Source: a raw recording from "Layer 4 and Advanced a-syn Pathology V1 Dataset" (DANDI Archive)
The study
Alpha-synuclein preformed fibrils, which seed Lewy-like aggregates, were injected into mouse primary visual cortex (V1), and neuronal calcium was later imaged there in vivo, in layer 4 (3-6 months) and at an advanced stage (11-13 months).

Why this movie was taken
It is one of many recordings collected to follow V1 activity, and was not chosen for what it shows. Live Thy1-jRGECO1a mouse 1229, 11 months after injection; the file does not say whether it received fibrils or was a control. The run is labelled DG, read as drifting gratings; stimulus times are not stored. Two-photon imaging of jRGECO1a, a red calcium indicator in excitatory neurons that brightens when they fire and does not label aggregates. Left: fluorescence, fixed contrast. Right: same field, rise above each pixel's 30th percentile in this clip, 0% (black) to +84% (white); fine speckle is noise, embossed edges are tissue motion. 150 frames, 0-59.6 s, from raw frames 709-1308 of 1500 (10 Hz, 4 averaged per frame, about 0.4 s apart). Frames were rigidly aligned (largest shift 11 px, which can leave streaked borders) and smoothed in time and space, so brief events are blurred. Bleaching not corrected. Scale not recorded; the picture may be rotated or mirrored.

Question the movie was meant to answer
Which cells or small structures, if any, change in calcium signal during the run, when, how often, and together or separately?

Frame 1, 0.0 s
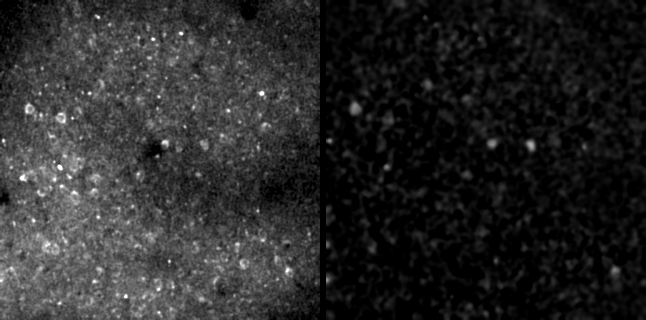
The field is a thin optical slice through visual cortex in a living mouse, where excitatory neurons expressing jRGECO1a sit in a dense weave of their own dendrites and axons. When a neuron fires, voltage-gated channels let calcium in and the indicator brightens; the signal then falls as calcium is pumped out, with a half-decay in V1 of about 0.1-0.4 s in other work (PMC6181368, PMC4846379), so it reports recent spiking. Several somata appear as rings because the indicator fills the cytoplasm and is largely kept out of the nucleus. The compact bright puncta could be neurites cut in cross-section, but in other work jRGECO1a also collects, unresponsive, in lysosomes (PMC4846379), and aged neurons carry autofluorescent lipofuscin, so brightness alone does not mean activity. The dark gaps are probably blood vessels.

Drifting gratings normally drive subsets of V1 neurons tuned to direction and orientation; the run asks which cells respond, and whether together, late after possible fibril seeding.

At the start the population is mostly quiet. Only a few somata stand clearly above their own baseline: the outer of three ring-shaped cells above the left-hand cluster, one cell at the border of the central dark gap, one beyond the gap and, more weakly, a distant lower-right cell. Most other labelled cells, including bright ones, are near baseline. A single frame cannot tell whether these cells are rising or decaying, or whether a grating is on.

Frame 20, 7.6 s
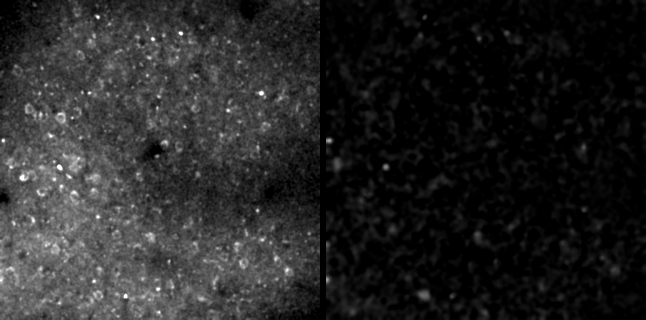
Small groups of neurons fire in brief, separate bouts rather than the whole population rising together. The cells raised at the start are back near baseline by 1.2 s, so their calcium was already near or past its peak. The middle cell of the trio above the left-hand cluster, called the left-hand ring from here on, then peaks at 0.8 s and again at 5.2 s, with quiet between. At 6.4 s three of the four starting cells rise again (the ring's outer neighbour, the cell beyond the gap and the distant lower-right cell), joined by a strong new soma and a few weaker ones. By 7.6 s they have mostly faded, and another soma near the field edge is active.

This return of an overlapping group probably reflects shared input, perhaps a grating, though stimulus times are missing. The fainter, widespread rise at 4.4-6.4 s probably reflects activity in the neuropil, because resting rings and puncta keep their place and contrast, so a focal shift is unlikely. One compact punctum beside the left-hand cluster stays elevated throughout, unlike a spiking soma; a steady offset from a clip-wide baseline says only that it is dimmer at other times.

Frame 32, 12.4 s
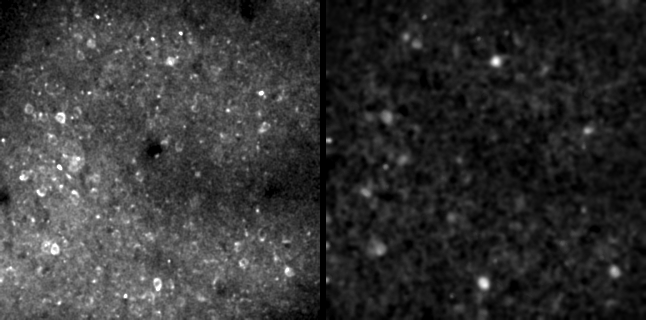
Neurons again fire in small, shifting sets, followed by a broader event at the end. The left-hand ring rises by 8.4 s, together with a small patch touching it, and is still raised at 9.2 s, when its outer neighbour joins it. A third soma, well across the field, is up at the same two times, so shared drive is possible. A soma in the left-hand cluster follows at 9.6-10.0 s. The outer neighbour then rises again at 11.6 s without the ring, while a soma near the upper edge has just peaked, so the adjacent pair is only partly coupled.

At 12.4 s about eight scattered somata are up together, several of them quiet at 11.6 s, against a diffuse neuropil rise. Two of these cells, far apart, climb from near baseline to about 75% above it in 0.8 s. Resting rings and puncta elsewhere keep their usual contrast and position at that moment, so the cells have not simply moved into the plane. This was most likely a shared burst of firing, driven by a common visual or arousal-related input. Puncta look relatively dim only because the neuropil around them rises. The persistent punctum remains elevated throughout, unrelated to these bouts.

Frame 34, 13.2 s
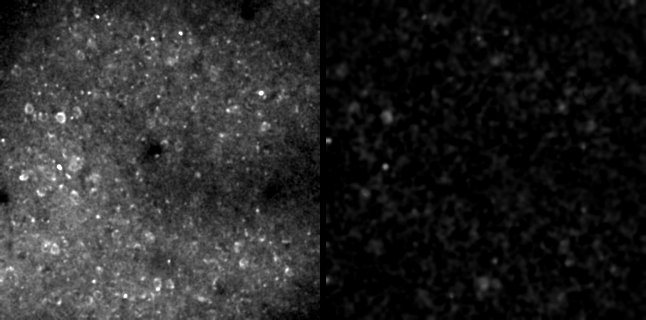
The shared burst ends quickly, as calcium is cleared from cells that have stopped firing. At 12.8 s the same somata are still raised, the upper one already weaker, while the left-hand ring reaches its own peak slightly later than the others. By 13.2 s nearly all have dropped close to baseline, together with the diffuse neuropil rise.

The fall takes about 0.8 s, from roughly 75% above baseline to under 25% in the two strongest cells. That suits this indicator, whose half-decay is a few tenths of a second at most in other work in V1 (PMC6181368, PMC4846379). The first step looks shallower than the second, but smoothing over neighbouring frames flattens peaks, so the shape gives no reason to suspect a change in depth. Resting rings and puncta also keep the same contrast before, during and after the burst. They stand out again only because the neuropil around them has dimmed.

The ring stays modestly raised, probably because it peaked last. The persistent punctum hardly changes, again independent of the somata.

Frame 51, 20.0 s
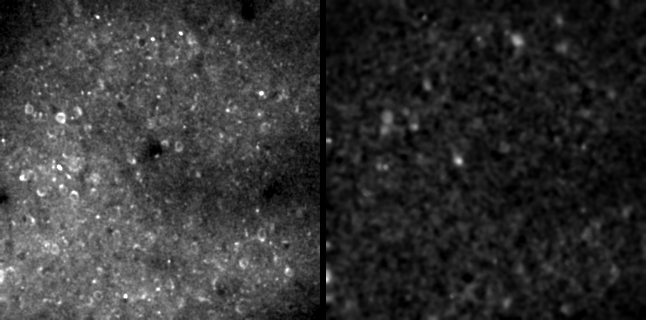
Neurons go quiet after the broad event, then fire in small, changing sets. At 13.6-14.4 s almost no soma is raised and the neuropil is dark. At about 15.2 s several scattered cells peak together, most strongly an upper-left soma and the cell beyond the central gap, along with the ring's outer neighbour; they have largely faded by 16.8 s, consistent with a brief burst and calcium clearance. At 17.2-17.6 s a different pair is up: the outer neighbour again and a soma in the lower-left group.

By 20.0 s the left-hand ring has risen without that neighbour, supporting their partial independence. A soma on the cluster side of the central gap is strongest, an upper-edge cell has climbed slowly since 18.4-18.8 s, and a small structure near the ring has already peaked at 19.2 s, so their onsets are staggered.

The 20.0 s set could share visual drive with the neuropil, which rises with it while resting structures hold their place and contrast. The persistent punctum stays raised; a second beside it is visible from about 18.4 s.

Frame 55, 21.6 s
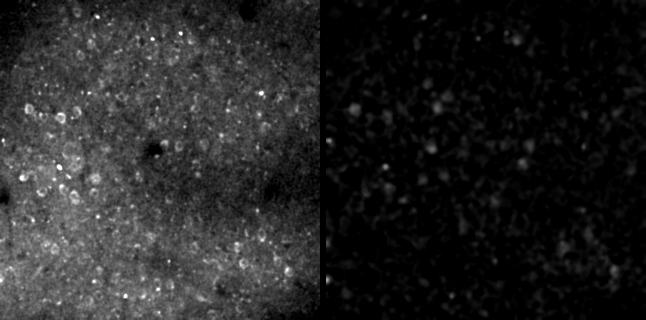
The left-hand ring fires the strongest event of this stretch, and it does so largely apart from its close neighbours. Its calcium climbs from about 37% above baseline at 20.0 s to a peak above 80% at 20.8 s, then falls to near baseline by 21.6 s, probably a short spike burst followed by clearance. A patch touching the soma brightens with it, and so does a thin process running from the soma toward the left-hand cluster, probably a dendrite or axon invaded by the same spikes. A small structure far across the field follows nearly the same course, perhaps through shared drive.

The cell on the cluster side of the central gap is already decaying as the ring peaks, while the ring's outer neighbour rises weakly and is highest at 21.2 s, so activity is staggered.

The neuropil peaks at 20.4 s and dims from 20.8 s. Resting rings and puncta keep their contrast, so this is better read as a shared input rising and ending than as a change in depth. The second punctum has gone; the persistent one remains.

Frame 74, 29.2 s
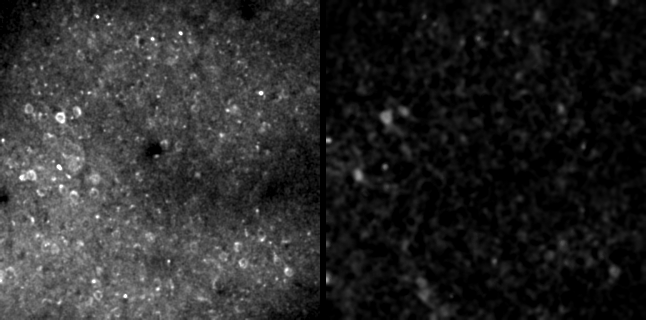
Neurons fire in turn, pass through a near-silent spell, then become active again. The left-hand ring's outer neighbour sinks by 22.4 s and then fires a second, separate bout at 23.2-24.0 s. A lower-right soma peaks at 23.6 s. At about 25.2-25.6 s a pale soma beside the persistent punctum lights partially, and at 26.4-26.8 s almost every cell and the neuropil are at their lowest.

At 28.0 s the outer neighbour peaks again with an edge cell and another lower-right soma, over a diffuse neuropil rise that suggests shared drive. By 29.2 s it has faded while the ring peaks and its inner neighbour is modestly up. A soma in the left-hand cluster also rises at 29.2 s. The tissue has not moved detectably, so these rises are better explained by firing.

The ring now shows a rhythm: clear peaks at 0.8, 5.2, 8.8, 12.8, 20.8 and 29.2 s, with weak ones near 17 and 25 s, lie close to steps of 4 s. A repeating grating could produce this, although stimulus times are missing. The outer neighbour does not keep this beat. The punctum remains.

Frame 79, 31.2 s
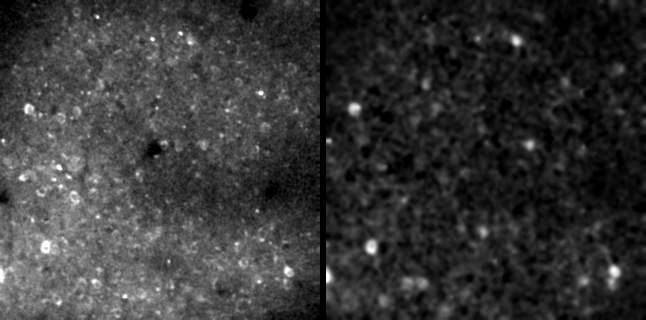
Neurons build up to another broad event, with staggered onsets that a single shift in depth would not produce. As the left-hand ring fades by 30.0 s, its outer neighbour and a lower-right pair begin to rise. An upper-edge soma and a lower-left soma climb from about 30.0-30.8 s. By 31.2 s these cells are strongly raised with a cell at the left edge, while a soma beyond the central gap joins as the neuropil rises everywhere, perhaps through shared visual or arousal-related drive.

The early part of this build-up, to 30.8 s, happens while resting rings and puncta stay sharp and in place, so it probably reflects spiking. At 31.2 s the tissue begins to move: resting puncta lose contrast for the first time in the run, and the lower-left soma's own neighbour fades. A depth shift therefore probably contributes to the late synchrony and neuropil rise.

The left-hand cluster soma fades from 30.0 to 30.8 s, before the plane moves, so calcium clearance is the likely cause. The persistent punctum weakens slightly at 31.2 s, which suggests that its signal depends on depth.

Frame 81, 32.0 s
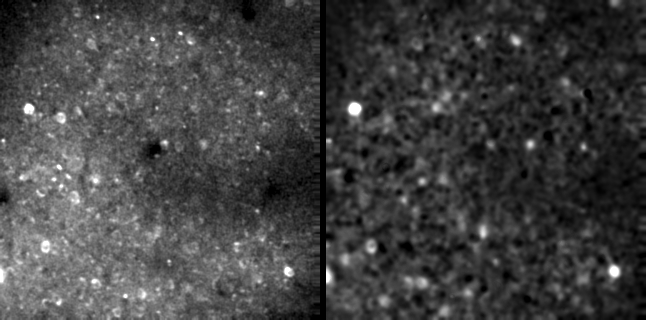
The neurons leave the shared event on separate courses, which favours individual firing over depth shift for the strongest cells. The left-hand ring's outer neighbour climbs steeply by 31.6 s and is still at its maximum at 32.0 s, so it has probably kept spiking. A lower-right soma stays strongly raised while the one just below it fades. The lower-left soma holds until 31.6 s and then drops, keeping its ring outline, which suits calcium clearance better than leaving the plane. The upper-edge soma also decays slightly, and the soma beyond the central gap peaks briefly at 31.6 s.

By 32.0 s the neuropil rises patchily as many weak spots appear, but resting puncta keep losing contrast. The tissue is therefore moving in depth, which probably explains part of this diffuse rise.

The left-hand ring goes from silent at 31.2 s to nearly 40% above its baseline at 32.0 s, and its touching patch rises with it. Many other structures of its plane are fading at this moment, and the rise comes on the ring's 4 s beat, so it has probably begun to fire.

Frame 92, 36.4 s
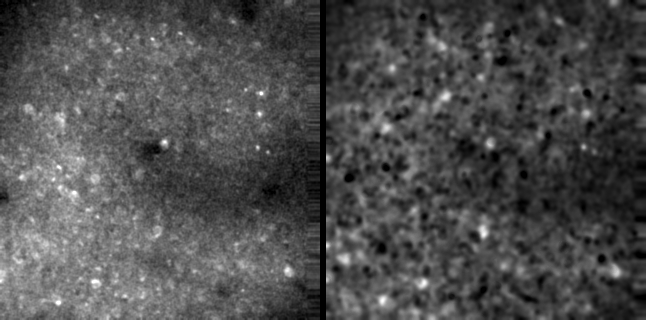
The shared event breaks up into separate courses while the tissue stays displaced in depth. The left-hand ring reaches its peak at 32.4 s, about 53% above baseline, and is back near baseline by 33.6 s, again a brief burst. Its outer neighbour falls steeply by 33.2 s but then stays 45-70% above baseline until 35.6 s, probably through continued spiking. The lower-right soma dips at 32.8 s, recovers by 33.6 s and stays at the display limit to 36.0 s; because this coincides with the displaced plane, better focus on the cell may be a large part of it.

A small structure below the left-hand cluster peaks at 33.2 s and declines over the next two seconds. A far-left soma is strong at 33.6 and 35.6 s and slightly weaker at 34.4-34.8 s, when the lower-left soma rises briefly. Changing depth may create part of this exchange.

The cell at the border of the central gap, raised since 32 s, strengthens at 35.2-35.6 s. By 36.4 s the neuropil signal reaches its highest level so far, but resting puncta have lost about half their contrast, so motion probably explains part of the rise and some of the apparent loss of activity.

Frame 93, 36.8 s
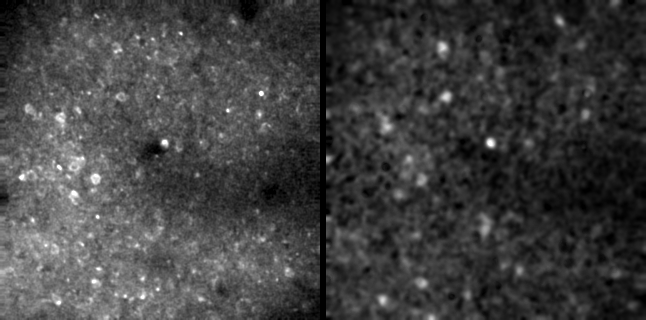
The tissue moves back toward its earlier depth, and the diffuse neuropil rise of 36.4 s begins to end, leaving a small set of raised neurons. The neuropil falls across the field within 0.4 s while resting rings sharpen again, especially in the left-hand cluster. Motion probably contributes, but jRGECO1a is fast enough for calcium clearance to do the same: the neuropil fell as quickly after the 12.4 s burst, when nothing moved.

The cell at the border of the central gap goes the other way: it was already strong at 35.6 s and is now the strongest in the field. Continued spiking is likely, although better focus may add to it. The left-hand ring and its touching patch are raised too, on the ring's usual 4 s beat. Two lower-left somata and two upper-field cells also stay raised through the shift, so their signals are less easily blamed on it. A soma below the gap and the lower-right soma weaken, through clearance or leaving the plane.

Several left-hand cluster cells are now modestly above baseline, but they reappeared with the refocusing, so firing is uncertain.

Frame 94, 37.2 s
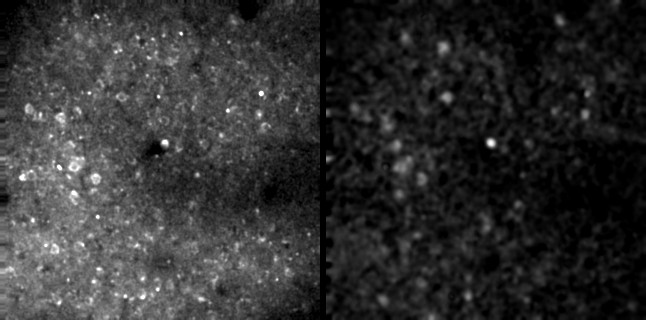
The tissue settles close to its earlier depth, while the cell at the border of the central gap remains strongly active. Most resting rings and puncta are sharp again, but about a tenth of the earlier puncta are missing, so the plane is probably not quite the one seen before 31 s. The neuropil dims again across the field, through refocusing, calcium clearance or both. The gap cell hardly changes against this darker background, so its calcium is probably being sustained by continued spiking. The two upper-field cells weaken only modestly.

In the left-hand cluster, one ring-shaped soma brightens over a wider area and a faint neighbour just above it newly rises. Both also become clearer in raw fluorescence, so they may be entering the plane rather than firing; nearby raised cells hold or dim slightly.

The two lower-left somata fade, one almost to neuropil level and less distinct in raw fluorescence. This weakens my earlier argument that their persistence set them apart from motion, though calcium clearance could also explain it.

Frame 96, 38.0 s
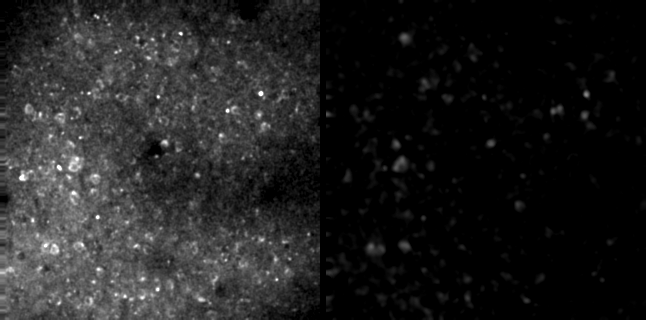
The central-gap neuron stops its sustained activity, and its calcium falls in two steps, from the strongest signal in the field to a weak one by 38.0 s. A fall over about 0.8 s suits calcium clearance once spiking ends, and the plane is now nearly steady, so clearance is the better explanation.

The neuropil drops to baseline in the same two steps, and most of the tissue is quiet. In the left-hand cluster one soma opens into a larger ring while its lower neighbour fades, which leaves room for small local changes in focus. Three lower-left somata are weakly up at 37.6-38.0 s; one peaks at about 29% above baseline at 37.6 s and is already falling, so brief, possibly shared firing is plausible, but they also stand out because the neuropil around them has gone dark.

Of the two upper-field cells, one has gone and the other is nearly so, while a separate cell near the upper edge stays up. Across the field a close pair is raised: the small structure that peaked with the ring at 20.8 s is decaying from a peak at 36.0 s, and the compact punctum just above it has stayed up since the plane settled.

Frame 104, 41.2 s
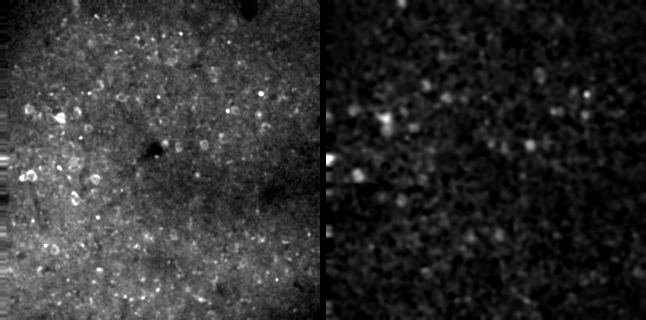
The left-hand ring fires its next strong event after a near-silent spell. By 38.4 s nearly every soma has fallen to baseline, and 38.8 s is the quietest point. Many rings stay visible, so low activity is a better explanation than loss of focus.

The neuropil then rises gradually from 39.2 s. The ring and the patch touching it brighten together by 40.0 s; the soma is far brighter by 40.4-40.8 s, about 80% above baseline, and has begun to fall at 41.2 s, probably a spike burst. The patch brightened with this soma around 20.4 s too, supporting a proximal dendrite, though an overlapping cell remains possible. The small structure across the field also peaks at 40.8 s, as it did with the ring at 20.8 s. The new peak lies 4 s after the ring's rise at 36.8 s, so its beat continues.

Another left-side soma is still climbing at 41.2 s, and the outer neighbour joins weakly. The cell beyond the central gap also rises. Resting structures hold their contrast through this rise, so it is unlikely to come from a depth shift.

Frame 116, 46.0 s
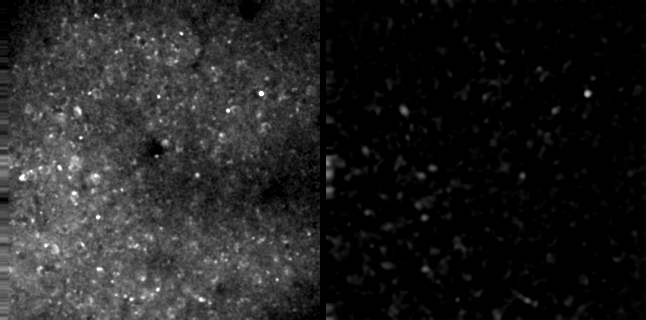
The active neurons change over, and then most of the field goes quiet. The left-hand ring's event is over by 42.0 s, while the other left-side soma peaks at about 42.8 s and fades through 43.6-44.4 s. Lasting over two seconds, this response probably needed repeated spiking, and because its ring stays clear while the neuropil is low, a depth shift is less likely. The left-hand ring's inner neighbour climbs more slowly, peaking at 43.6 s alongside weaker cells near the central gap and upper edge.

At 44.4-44.8 s the ring and its touching patch fire again, to more than half above baseline, with a diffuse neuropil rise as the inner neighbour fades; by 46.0 s this reverses. The ring's peak comes 4 s after its last one, and the plane is steady, so the exchange probably reflects different timing of firing rather than focus. The small structure across the field rises with the ring.

By 46.0 s the neuropil is at baseline and most somata are dark. One compact punctum across the field stays raised throughout, not following the somata.

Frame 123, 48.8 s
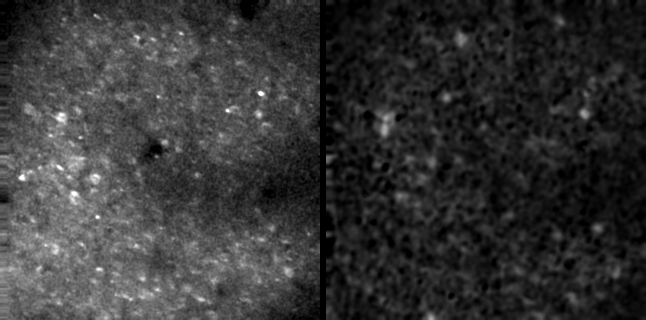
The left-hand ring's inner neighbour fires a clear burst, then activity passes to other cells as the tissue begins to move again. Its calcium builds slowly from 46.0 s and steeply to a peak at 47.2 s, while the neuropil is still low and nearby rings and puncta stay sharp. Spiking is therefore likely, and focus alone cannot explain this cell's alternation with the ring. By 48.0 s it has mostly faded.

The small soma just below the compact punctum across the field is then strongly up, with an upper-edge soma. Both hold at 48.4 s and fall by 48.8 s, the first more steeply. They appear while many puncta remain sharp, so brief, possibly shared firing is plausible.

The left-hand ring and its touching patch rise from 48.0 s, before the plane moves and again about 4 s after their last bout, so they are probably firing. By 48.8 s, however, puncta are smeared and rings blurred across the field, so motion contributes to the diffuse neuropil rise and makes the size of the ring's peak uncertain. The compact punctum loses its elevated signal over the same interval, suggesting it too depends on focus.

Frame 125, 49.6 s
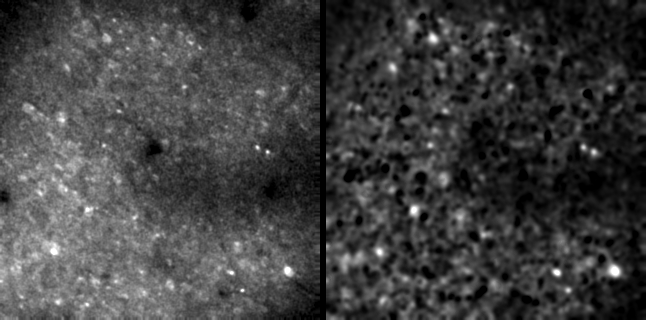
The tissue moves to a clearly different depth, so most of the apparent new activity is structures entering the plane. Streaked puncta at 49.2 s mark motion under way. By 49.6 s the left-hand cluster rings and the two brightest puncta across the field have vanished or faded, leaving signal well below baseline where they sat. Other puncta take their place, including a close pair across the field. Such paired gain and loss, with a patchy neuropil rise, is not expected from firing. The new scene resembles the displaced plane of 33-36 s more than the resting one, so the tissue has probably moved the same way again.

A lower-right soma brightens steeply by 49.2 s and is very bright at 49.6 s. The same cell was at its brightest during the earlier displacement and silent at 38-48 s, so coming into focus probably explains much of this. A lower-left soma that is also outlined in the resting plane climbs from near baseline to about 75% above it between 48.8 and 49.6 s, and firing is more plausible there, though not certain.

The left-hand ring and its touching patch lose their raised signal as the plane changes, so when their firing ended cannot be judged.

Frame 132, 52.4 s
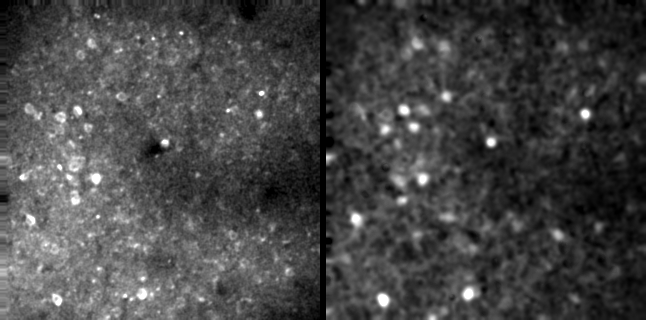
The tissue holds its displaced depth until about 51.2 s, giving a short view of other neurons, and then returns towards the earlier plane. While the close punctum pair across the field stays in view, a ring-shaped soma just beside the left-hand cluster is bright from 50.0 s, peaks at 50.4 s and fades by 51.6 s. An upper-edge soma follows nearly the same course. Both were also bright in the similar displaced plane near 33 s, so focus adds to their signal, but their decline while the plane still holds makes brief, possibly shared spiking plausible. The lower-right soma stays at the display limit for as long as the plane is displaced, which shows no separate bouts.

At 52.0 s signal refills the sites that had fallen below baseline, and the pair disappears. By 52.4 s about ten somata, including left-hand cluster cells, the ring's inner neighbour, the central-gap cell and two lower cells, are well above baseline, many at more than 80%, and the neuropil is about 15% up. Refocusing alone should mostly restore baseline, so shared firing probably contributes, although motion could exaggerate the synchrony. The lower-right soma's disappearance is probably loss of focus.

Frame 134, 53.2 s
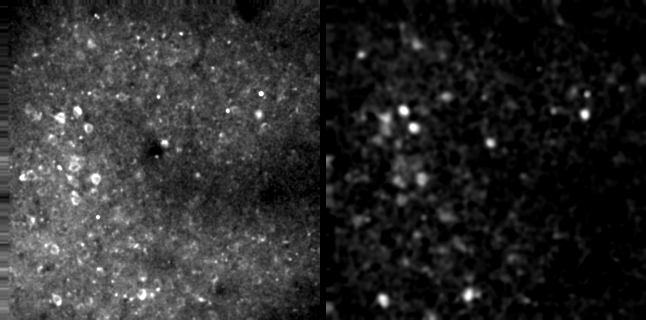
The shared event breaks up at cell-specific rates, which supports real firing behind part of the synchrony at 52.4 s. An adjacent pair of left-side somata and the soma below the compact punctum across the field stay strongly raised to 53.2 s, so they have probably kept spiking. The central-gap cell and the two lower-field somata weaken but remain clear. A soma in the lower left-hand cluster falls faster, yet keeps a sharp ring in raw fluorescence, which suits calcium clearance better than leaving the plane. The far-left soma drops almost to neuropil level and loses its ring outline, so defocus may hasten its decay.

The neuropil falls across the whole field, more steeply in the second 0.4 s, as many rings and puncta sharpen. Tissue settling therefore probably contributes, along with any ending of shared input. One cell of the persistent pair also becomes clearer in raw fluorescence, so its sustained signal may be partly focus.

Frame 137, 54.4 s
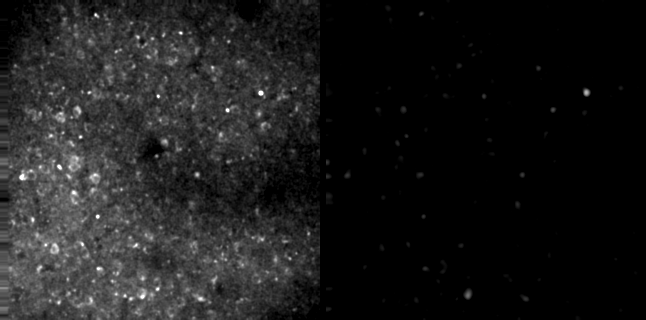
The active neurons stop firing together and nearly the whole field falls silent, as calcium is probably cleared after the shared event. The adjacent left-side pair, the central-gap cell and the soma below the compact punctum weaken sharply by 53.6 s. All are faint by 54.0 s and change little afterwards, a fast-then-slow decline that suits clearance once spiking ends. The left-hand ring, raised with them at 53.2 s, goes dark at the same time. Several somata, including the upper cell of the pair and left-hand cluster rings, keep their outlines in raw fluorescence and puncta stay sharp, so general loss of focus is a poor explanation. The pair's lower cell and one of the two lower-field somata lose their outlines, however, so a small depth change may hasten their fall.

Two other somata, above and beyond the pair, become weakly visible at 53.6-54.0 s and fade, either brief firing or refocusing.

The compact punctum keeps a nearly constant signal as the somata and neuropil go dark, and so ends as the strongest in the field. It regained this level when the plane returned, which supports focus rather than spiking as its source.

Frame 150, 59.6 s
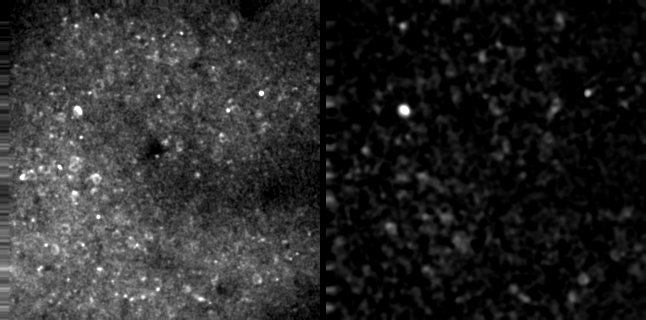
The left-hand ring's inner neighbour fires two separate bouts and ends the clip strongly active. Its calcium rises by 55.2 s while the neuropil is still dark, holds near its peak at 55.6-56.4 s and is almost cleared by 57.2 s. It stays weak at 58.0 s, climbs by 58.8 s and is again the strongest signal at 59.6 s. The plane is steady throughout, so spike bursts are the likely cause.

The small soma below the compact punctum also rises twice, peaking at 56.0 s and again at 58.4 s, but has nearly gone as the first cell peaks at 59.6 s. Their overlap suggests some shared drive without fixed coupling. The left-hand ring and its touching patch show a weaker bout at 56.4 s, once more on the 4 s beat. At 56.4-57.2 s a ring-shaped soma just beyond the central-gap cell, on the rim of the dark gap, lights briefly; the central-gap cell itself rises only weakly.

At 59.6 s the neuropil is close to baseline and most other neurons are silent, so this last burst belongs to one cell rather than to the population. The punctum stays raised, little changed.

